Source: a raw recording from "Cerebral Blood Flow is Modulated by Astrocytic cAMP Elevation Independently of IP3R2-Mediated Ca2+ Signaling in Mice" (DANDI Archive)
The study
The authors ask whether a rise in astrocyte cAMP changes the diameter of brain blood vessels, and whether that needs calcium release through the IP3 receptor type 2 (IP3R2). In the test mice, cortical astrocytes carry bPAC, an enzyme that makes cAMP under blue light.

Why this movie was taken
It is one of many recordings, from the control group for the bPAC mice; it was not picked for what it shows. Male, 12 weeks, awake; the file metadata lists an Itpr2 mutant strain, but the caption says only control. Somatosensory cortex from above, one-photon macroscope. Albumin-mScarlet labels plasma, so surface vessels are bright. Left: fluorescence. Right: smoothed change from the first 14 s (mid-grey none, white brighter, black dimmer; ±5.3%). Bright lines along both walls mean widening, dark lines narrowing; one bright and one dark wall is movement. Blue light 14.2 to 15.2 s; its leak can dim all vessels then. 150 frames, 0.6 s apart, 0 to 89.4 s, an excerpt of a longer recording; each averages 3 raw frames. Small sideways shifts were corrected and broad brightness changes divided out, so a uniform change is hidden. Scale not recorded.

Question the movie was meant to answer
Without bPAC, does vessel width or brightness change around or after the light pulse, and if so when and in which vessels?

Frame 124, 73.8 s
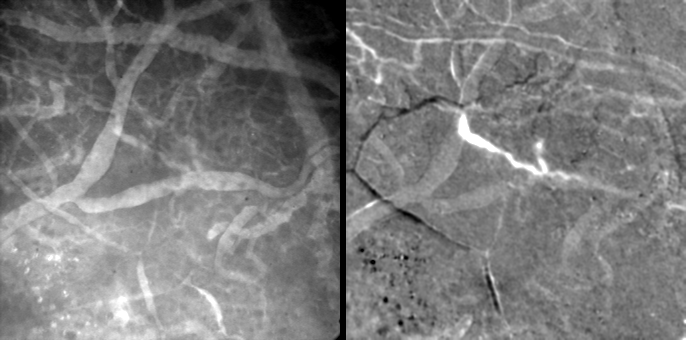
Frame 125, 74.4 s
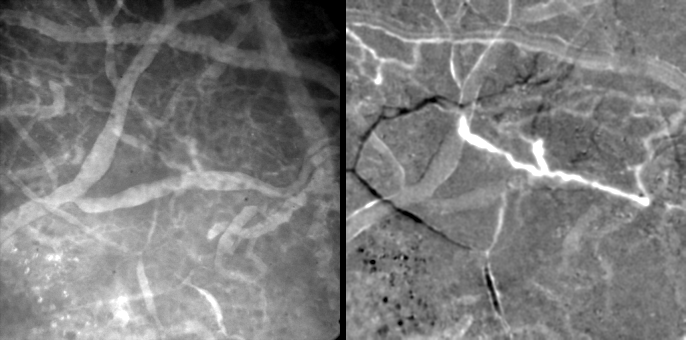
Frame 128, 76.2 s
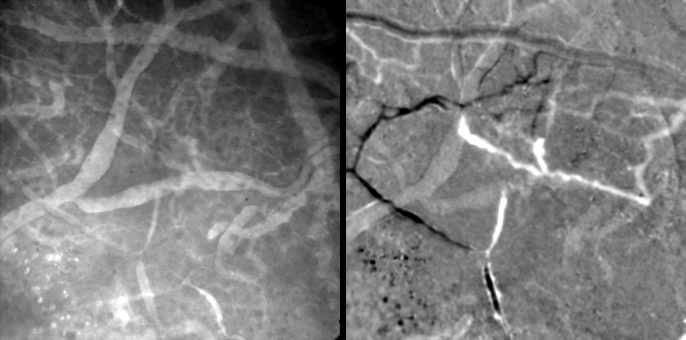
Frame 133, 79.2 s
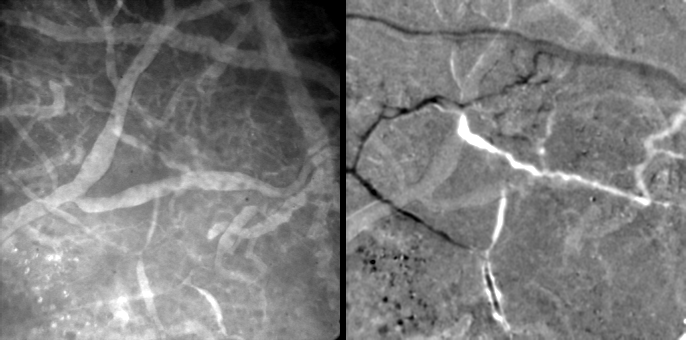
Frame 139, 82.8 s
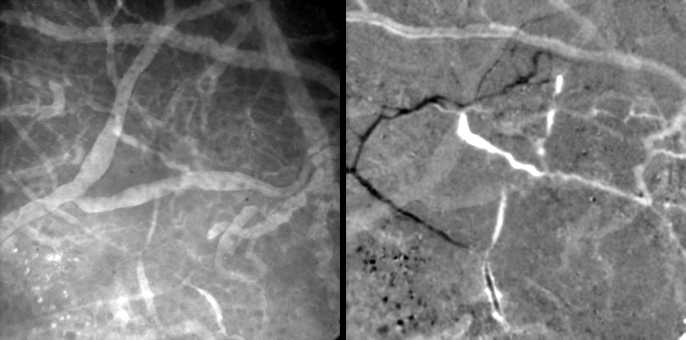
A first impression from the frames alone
Flow apparently reverses, and the vessel fills within about 1 s and empties in its usual direction. Earlier plasma slugs moved toward the left segment (23.4 to 27.0 s and 36.6 to 38.4 s). At 73.2 to 74.4 s a much stronger signal spreads away from that segment, becoming visible in raw fluorescence, and at 84.0 to 86.4 s the plasma retreats toward it. A temporary reversal in a low-pressure connecting vessel would explain all three phases. Opening of a partly collapsed lumen could explain the fast filling, and the vessel crosses the central trunk without following it, so it may be dural. A separate bright spot appears ahead of the front, so filling from both ends is not excluded.

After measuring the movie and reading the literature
Plasma briefly runs backwards through a connecting vessel
Once in a 90-second recording of an awake mouse, after the largest widening of nearby brain arterioles, one thin surface vessel filled within about a second with bright, probably red-cell-poor plasma running against the direction of three earlier plasma slugs, and about 11 seconds later half of it cleared in the earlier direction.

The tests this claim most needs cannot be run here: unaveraged 5 Hz frames, depth, and movement or pressure records. One test I could run came out against my first mechanism, below.

What is seen, once: a thin vessel crossing the central trunk is nearly invisible for most of the movie. Three of three bright plasma slugs run leftward along its proximal half at about 29-42 px/s. At 73.2-74.4 s it fills with bright fluid in the opposite order, from the left to the far tip of the 228-px path, within about 1.1 s (rho 0.97). From 84 s the proximal half clears leftward, starting at the side-branch junction. The distal half fades without a front, so the first reader's reversal-and-return holds for about half the vessel. The bright spot ahead of the front lies on the side branch and is separate. That branch later shows bright fronts from both ends.

What surrounds it: arteriole walls brighten, meaning widening, at 69.6-72 s. This was the largest of four such rises; the other three were not followed by a reversal. Two branches at the left junction dim, halving their contrast for about 12 s, and recover during the flush.

What is untested is cause. I first read the dimming as narrowing along the whole branch at once. The re-check contradicts this: early dimming starts near (20,130) and spreads both ways, including toward the junction (rho 0.98 in 8 blocks, and -0.69 in 13 blocks). Early dips are small against noise. Red-cell-rich inflow pushing plasma ahead is now as likely as narrowing. I also withdraw the argument that the lumen was visibly open: double rims appear in 3 of 14 stretches. Dural depth is inferred from crossing and from the preparation.

Could processing produce it? Averaging three raw frames blurs the fill to 0.6 s steps and makes speed approximate, but cannot reverse order across three successive frames. Division of broad brightness and the difference panel cannot move a narrow front; the fluorescence panel shows it. Projection through the one-photon depth hides which layer is involved and could overlay vessels, though centrelines agree within 0.4 px. The 90 s excerpt limits the count to one.

Nearest opened work is PMC4181491: dural constriction with pial dilation in locomotion, by diameter only. What remains new is one instance of direction change with plasma filling. No comparable event was seen in five other movies, though front order was tested in only one.

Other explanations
1. Opening of a partly collapsed or poorly filled vessel from the left, without reversing an established stream (20% proximal; open distally, where no earlier flow is seen). For: fast front, dim vessel beforehand, rims in only 1 of 7 proximal stretches. Against: 3 slugs used the path earlier. It would still be entry from the opposite side.
2. Far-end or two-ended filling of MAIN (under 5%): rho 0.97 outward, tip last.
3. Motion, focus or processing (under 3%): shifts at most 0.1 px; adjacent vessels change with opposite sign; the fluorescence panel shows it. Cell sharpness fell about 10-15% from 69 s and did not fully recover, so slight axial movement is possible.
4. Expulsion of the left plasma pocket alone: it is bright at 72.6 s and gone at 73.2 s, but seems too small to hold 228 px bright (inference).
5. Blue light (under 3%): ended 58 s before.

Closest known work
Nearest opened: PMC4181491 (Gao & Drew abstract): 29 dural vessels in 11 mice constricted in locomotion (about -11%), 8 did not respond, 3 dilated, all pial vessels dilated. Same: superficial vessels responding opposite to pial ones in awake mice. Different: diameter only. Left as new: direction change and plasma filling in a connecting vessel, seen once.
PMC13171100 (passages opened): dural arteries constrict, pial arteries dilate in locomotion; no flow direction in passages read.
PMC11931294 (passages opened): early blood-volume decrease in large draining veins with locomotion; the search word 'reversal' brought no flow-reversal passage.
PMC10487464 (passages opened): same label and macroscope through thinned skull, dural vessels observable; no reversal in passages read.
PMC9270315 (abstract only): model in which a redundant connecting vessel and red-cell splitting can produce oscillating flow; theory.

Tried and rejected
Rejected: far-end filling, shift artefact, second overlying vessel. Withdrawn: simultaneous DARK dimming and open-lumen proof. Not usable: following slugs into DARK or UPDARK (correlations at most 0.25 at lags 0 to +4), so upstream and downstream roles are unknown; direction in rec_16130391; parts of kymographs in rec_16130385 and the bPAC movie blank from path weighting. LOW fills slowly with no order (rho -0.18), so the travelling front is not general in this field. Cannot run here: unaveraged 5 Hz frames, rest of recording, depth, behaviour.

